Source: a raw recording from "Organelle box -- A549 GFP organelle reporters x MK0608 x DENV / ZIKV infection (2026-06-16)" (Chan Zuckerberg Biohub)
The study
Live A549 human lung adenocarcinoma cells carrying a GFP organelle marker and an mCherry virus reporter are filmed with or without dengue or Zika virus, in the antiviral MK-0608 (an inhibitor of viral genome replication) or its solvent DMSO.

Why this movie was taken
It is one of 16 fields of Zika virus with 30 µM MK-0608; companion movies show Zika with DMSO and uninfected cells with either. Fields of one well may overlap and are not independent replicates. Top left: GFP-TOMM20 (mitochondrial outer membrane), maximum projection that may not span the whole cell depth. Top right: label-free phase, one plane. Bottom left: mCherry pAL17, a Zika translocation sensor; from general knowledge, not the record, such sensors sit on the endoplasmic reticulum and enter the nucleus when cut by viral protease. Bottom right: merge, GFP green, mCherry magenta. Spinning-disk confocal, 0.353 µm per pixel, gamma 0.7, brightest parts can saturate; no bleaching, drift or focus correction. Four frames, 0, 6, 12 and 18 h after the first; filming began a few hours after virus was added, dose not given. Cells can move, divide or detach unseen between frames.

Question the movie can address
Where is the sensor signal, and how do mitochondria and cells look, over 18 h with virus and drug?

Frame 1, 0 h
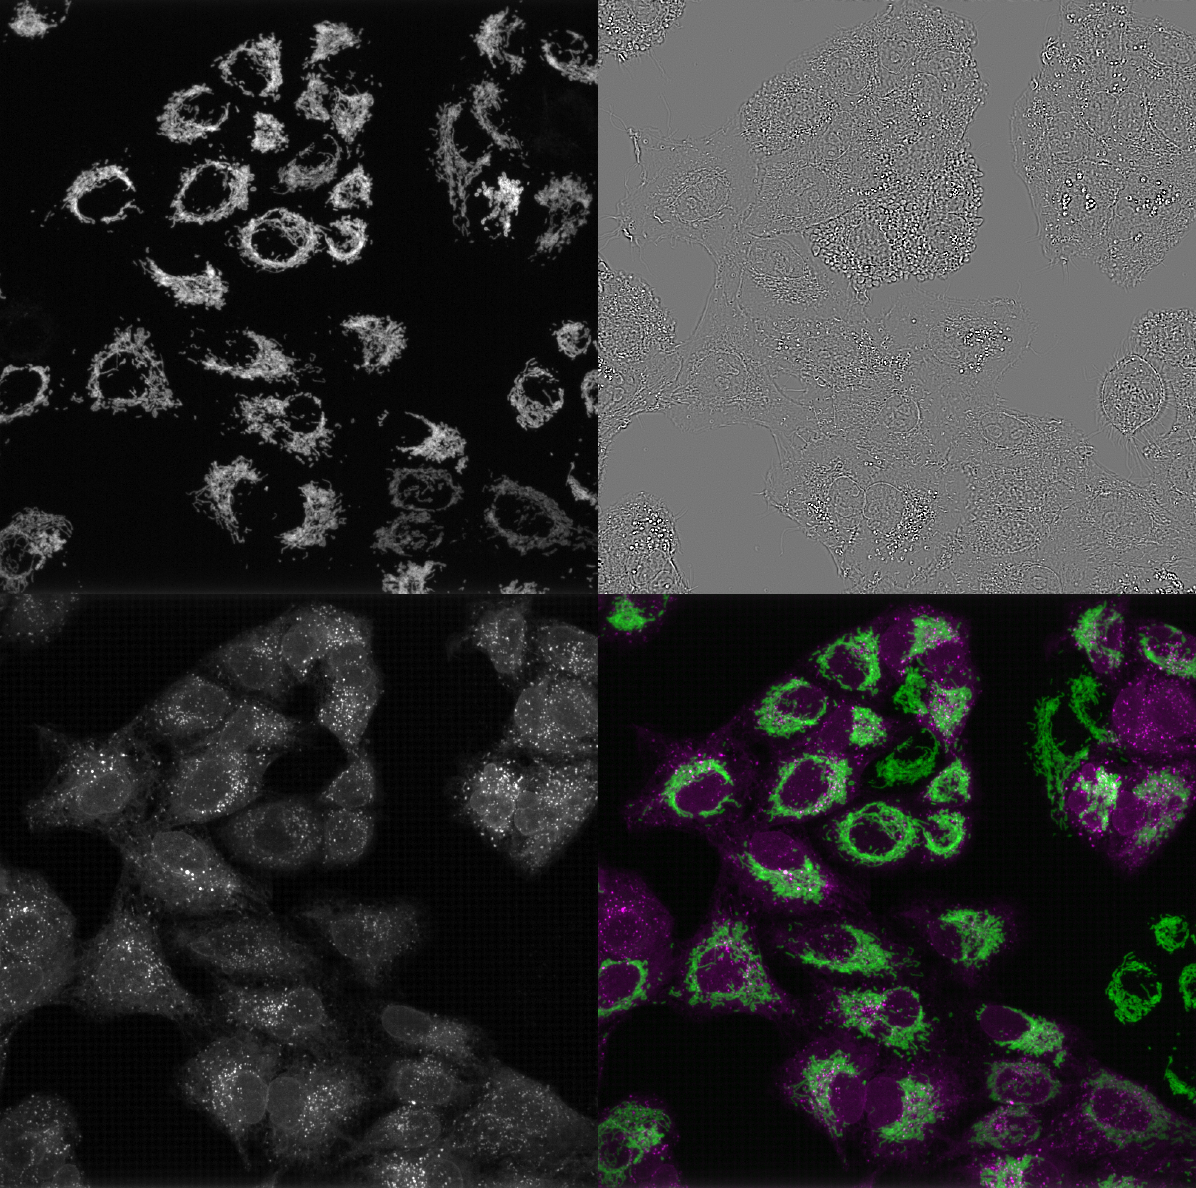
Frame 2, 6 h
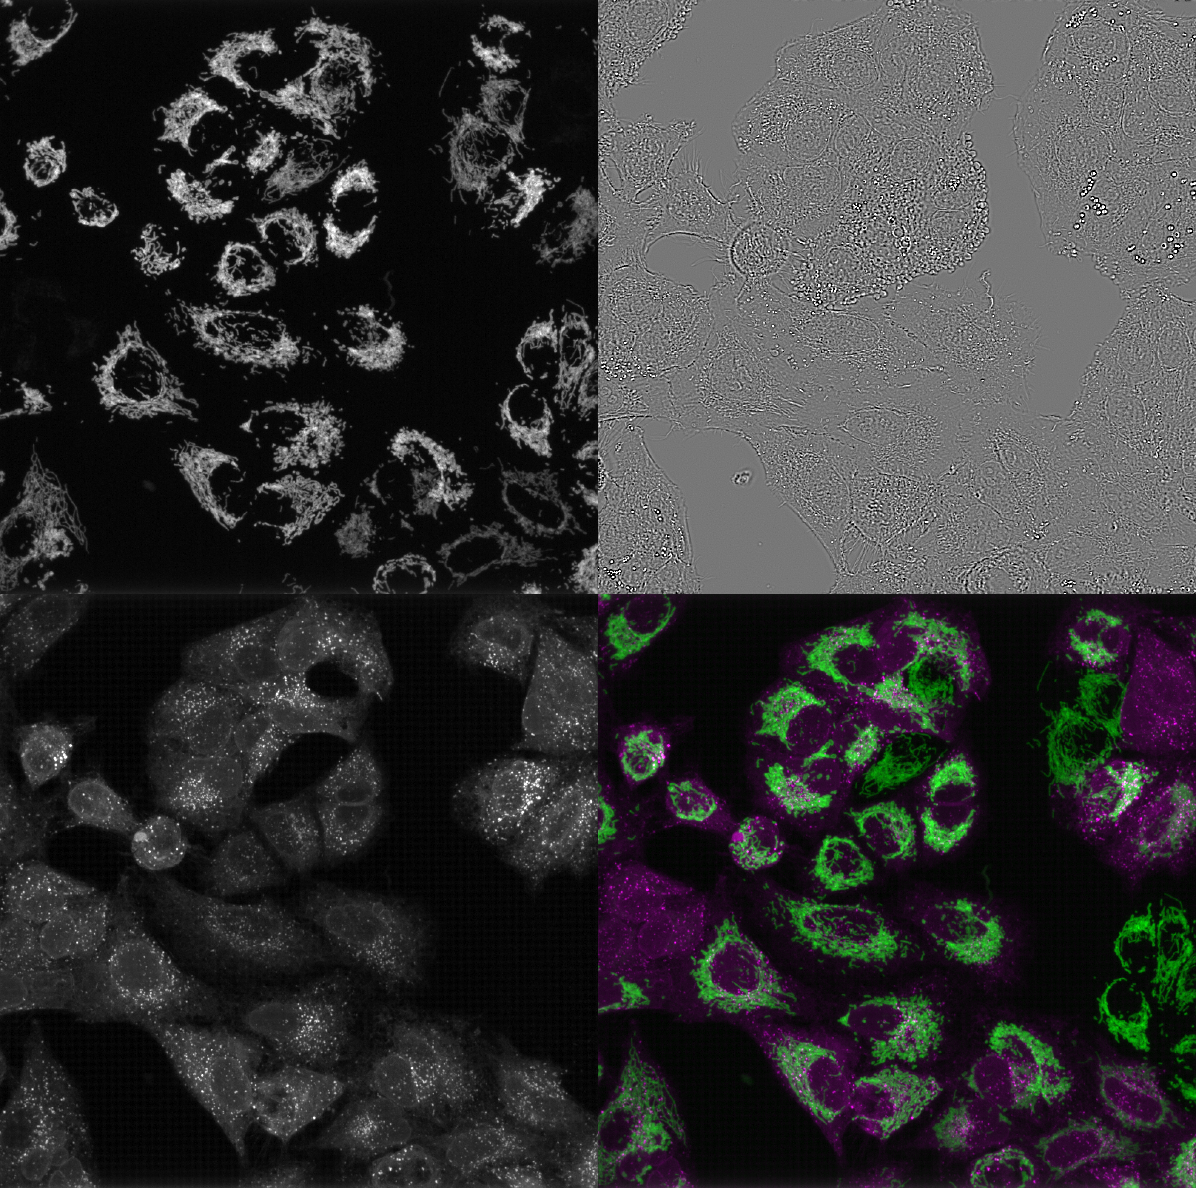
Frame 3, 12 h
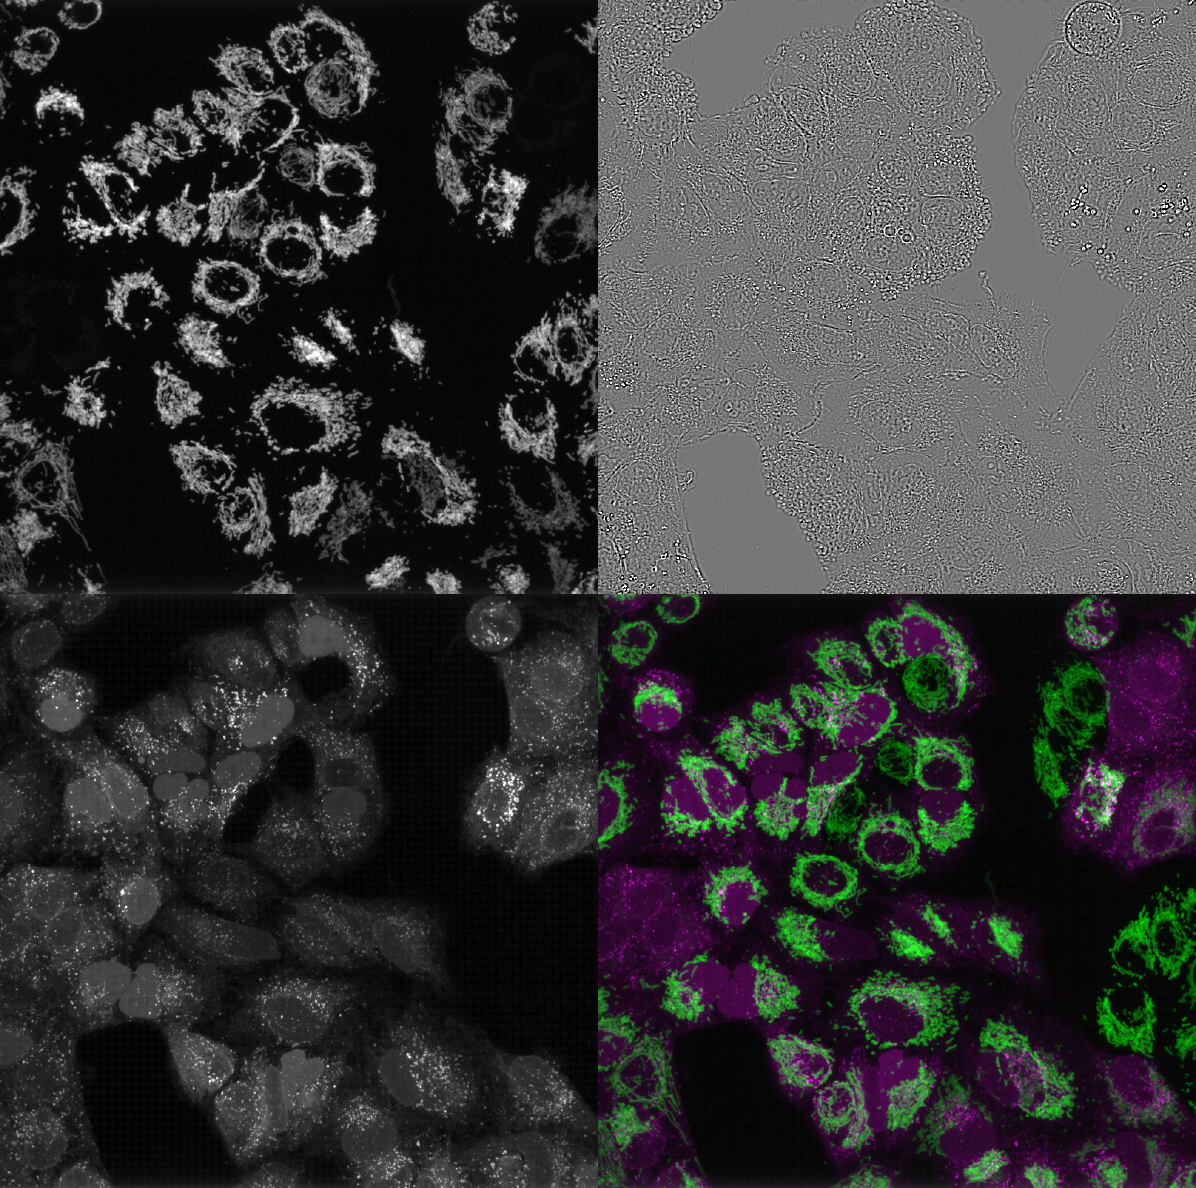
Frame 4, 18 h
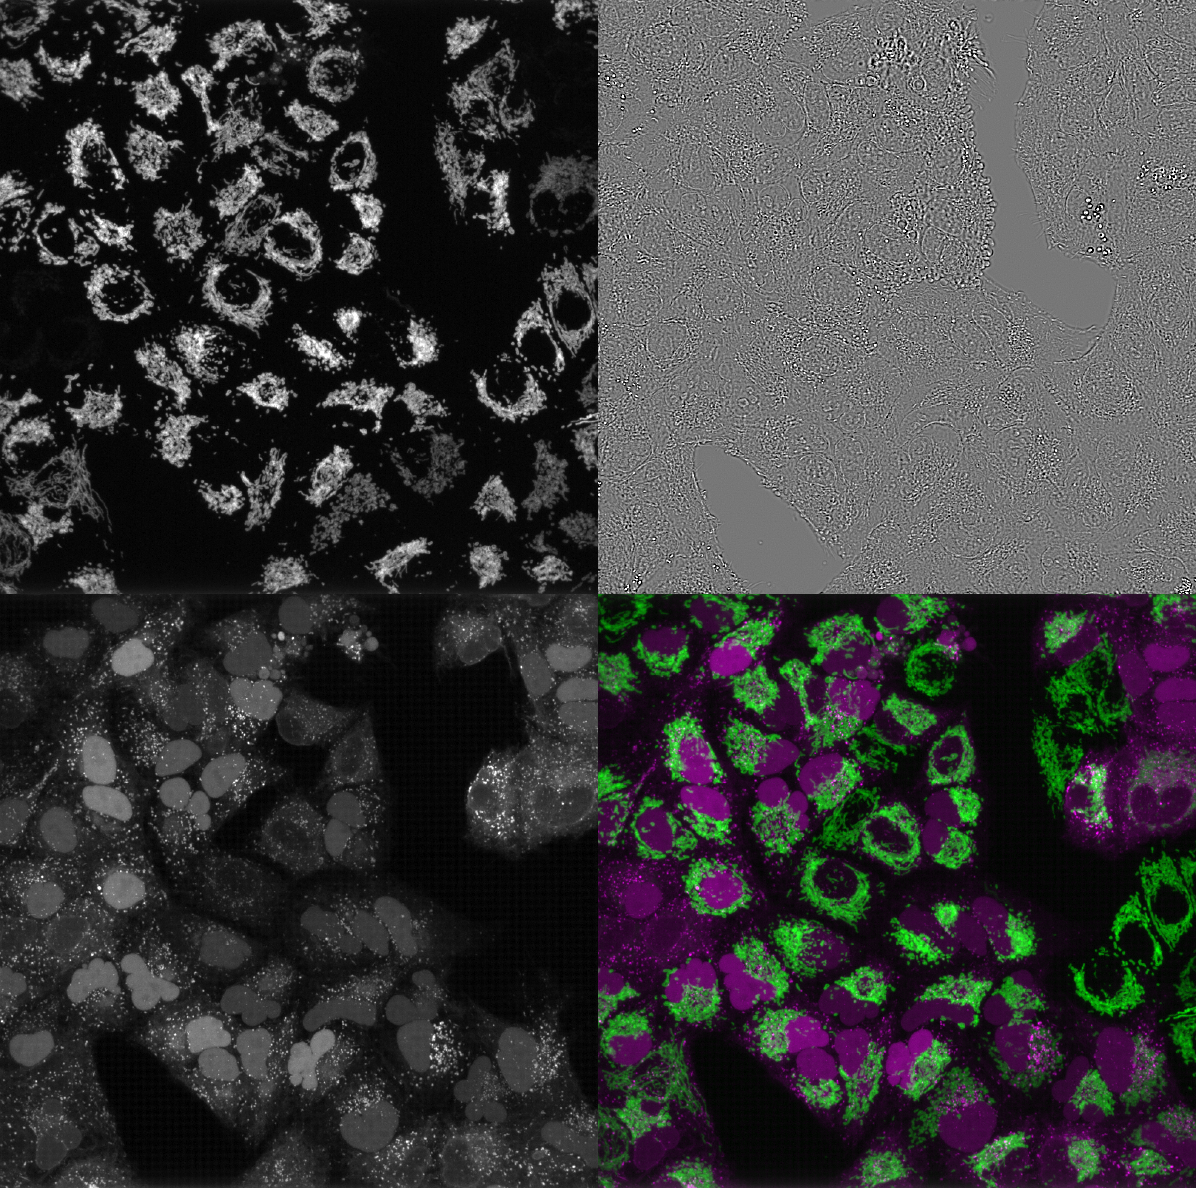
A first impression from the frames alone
Filled nuclei become kidney-shaped or lobed, with mitochondria in the hollow. At 12 h a few filled nuclei, and at 18 h many, are indented, with compact TOMM20 signal in or beside the concavity. Earlier notes find the shape strongly in infected DMSO cells and only occasionally in uninfected ones. Inference: a juxtanuclear viral replication compartment or reorganised cytoskeleton may deform the nucleus and gather mitochondria there. The unfilled nuclei of earlier frames are poorly outlined, so filling itself makes lobes easier to see.

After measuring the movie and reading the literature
Some Zika-infected nuclei fold around mitochondria
In one Zika-exposed, drug-treated field about 14 of 42 nuclei lit by the infection sensor were kidney-shaped or lobed, and in 9 of 10 measured ones mitochondria were denser in the hollow; similar nuclei were rarer, but present, in uninfected cells, and the cause was not tested.

What could not be tested comes first. No nuclear dye, viral marker or cytoskeletal marker is in these movies, and my attempt to outline unfilled nuclei failed on nuclei I could see were lobed. Whether infection causes the shape is therefore open.

The shape is real. In this Zika plus MK-0608 field the sensor fills a few nuclei at 12 h and about 42 at 18 h. About 14 of the 42 are crescents, kidneys or trefoils; the other two thirds are not. Clear examples have solidity 0.83-0.90 against 0.93-0.96 for clear ovals.

Mitochondria in the hollow also hold here: TOMM20 is denser there than elsewhere round the nucleus in 9 of 10 (median 1.6-fold, p=0.006). In Zika with DMSO it is 7 of 9 (p=0.30), in a second drug field 0 of 2, so 16 of 21 overall. Crops show a compact mitochondrial ball, sometimes a ring with sensor puncta inside. Against a special arrangement, puncta are not enriched in hollows, and mitochondria are one-sided beside oval nuclei too, without a significant difference. Maximum projection could also drop mitochondria from above or below into a hollow, and overlap could mimic lobes in touching nuclei.

The shape repeats in both other infected fields: about 16 of 40 filled nuclei with DMSO, where it is already clear at 12 h, and about 7 of 32 in the same drug well. It is not absent from controls: about 11 of 150 outlined nuclei across three uninfected fields, some with the same mitochondrial nest, and some unfilled nuclei at 0 h in infected wells. The counts were mine and unblinded, filling makes lobes conspicuous, and each condition is one well. Infection seems to increase a shape A549 nuclei already adopt; by how much is uncertain.

My preferred cause, at about even odds, is a one-sided body at the centrosome that dents the nucleus. In A549 cells Zika and West Nile vesicles gather at the microtubule-organising centre in a vimentin cage, and West Nile condenses mitochondria there. Zika compartments in other human cells are toroids round the centrosome. Without virus, vimentin drives lobed A549 nuclei under TGF-beta. Visibility bias and faulty mitosis remain; one flower-shaped nucleus stands near where a rounded cell stood six hours earlier.

PMC13288479 is the nearest paper I opened. What is left is nuclear lobing in living, sensor-positive Zika cells, also under a replication inhibitor; incomplete inhibition explains that equally well. The archive's virtual nuclear stain, scored blind, would be the quickest test.

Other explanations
1. Visibility bias: filling reveals lobes A549 nuclei already have (about 28%). For: lobed unfilled outlines in uninfected fields and at 0 h in infected wells (D5_9 at 490,205; D5_1 at 340-385,50). Against: many unfilled outlines are legible through the sensor's nuclear rim and most are oval by eye. Rim tracing gave solidity <=0.90 in 5 of 94 uninfected nuclei but collapsed on known lobed ones, so it supports neither side. 2. Faulty mitosis leaving multilobed nuclei (about 12%). For: one flower-shaped C5_2 nucleus lies near where a rounded cell was 6 h before; PMC5303270 abstract reports spindle mispositioning. Against: identity across 6 h not established; smooth kidneys around a cluster fit denting better. 3. Stress, early death, crowding or well differences (about 10%). For: one well per arm; blebbing cells at top of frame 4. Against: lobed C5_2 nuclei persist from 12 to 18 h without fragmenting; uninfected fields look at least as crowded, not measured. 4. Projection, overlapping neighbours or segmentation: true for some pairs (5/6, 11/12); unlikely for isolated crescents and trefoils.

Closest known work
Nearest opened: PMC13288479 (passages): Zika and West Nile in A549, one-sided replication vesicles at the MTOC, vimentin cage, mitochondria condensed with the vesicles (shown for West Nile, 30 h). Same cell line and clustering; differs: fixed cells, no nuclear lobing in the passages read, no replication inhibitor in them. Left as new: nuclear lobing in living sensor-positive Zika cells, with and without MK-0608. PMC13517270 (opened, passages): toroidal Zika compartment beside the nucleus, NS3 alone makes a similar body; no match for kidney, deform, indent or nuclear morphology. PMC8699624 (opened by keyword, no match for nuclear shape or mitochondria; abstract: toroidal viroplasm organised by microtubules). PMC11647624 (opened, passages): vimentin at nuclear concavities, lobulated A549 nuclei after TGF-beta, no virus. PMC10766649 (opened by keyword): SUN2 and cytoskeleton in flavivirus replication, no nuclear-shape passage. PMC9640912 (opened by keyword): dengue protease-dependent reporter, only references matched. PMC3447744 (abstract only): kidney-shaped nucleus round the cytomegalovirus assembly compartment. PMC5303270 (abstract only): Zika spindle and centriole defects.

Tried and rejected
Automatic segmentations of filled nuclei caught puncta-rich cytoplasm and merged neighbours; their fractions, also low in solidity for uninfected movies, were not used as a control comparison. Rim tracing of unfilled nuclei failed on positive controls. Sensor puncta in hollows: no enrichment. Polarity, lobed against oval: not significant in three fields. Hollow enrichment in D5_1: 0 of 2. Tracking a nucleus through filling: same-place crops only, identity not established before 12 h. Not done: blinded scoring, hollow test in uninfected lobed nuclei, measured cell density, lobing against sensor brightness, remaining four listed movies.

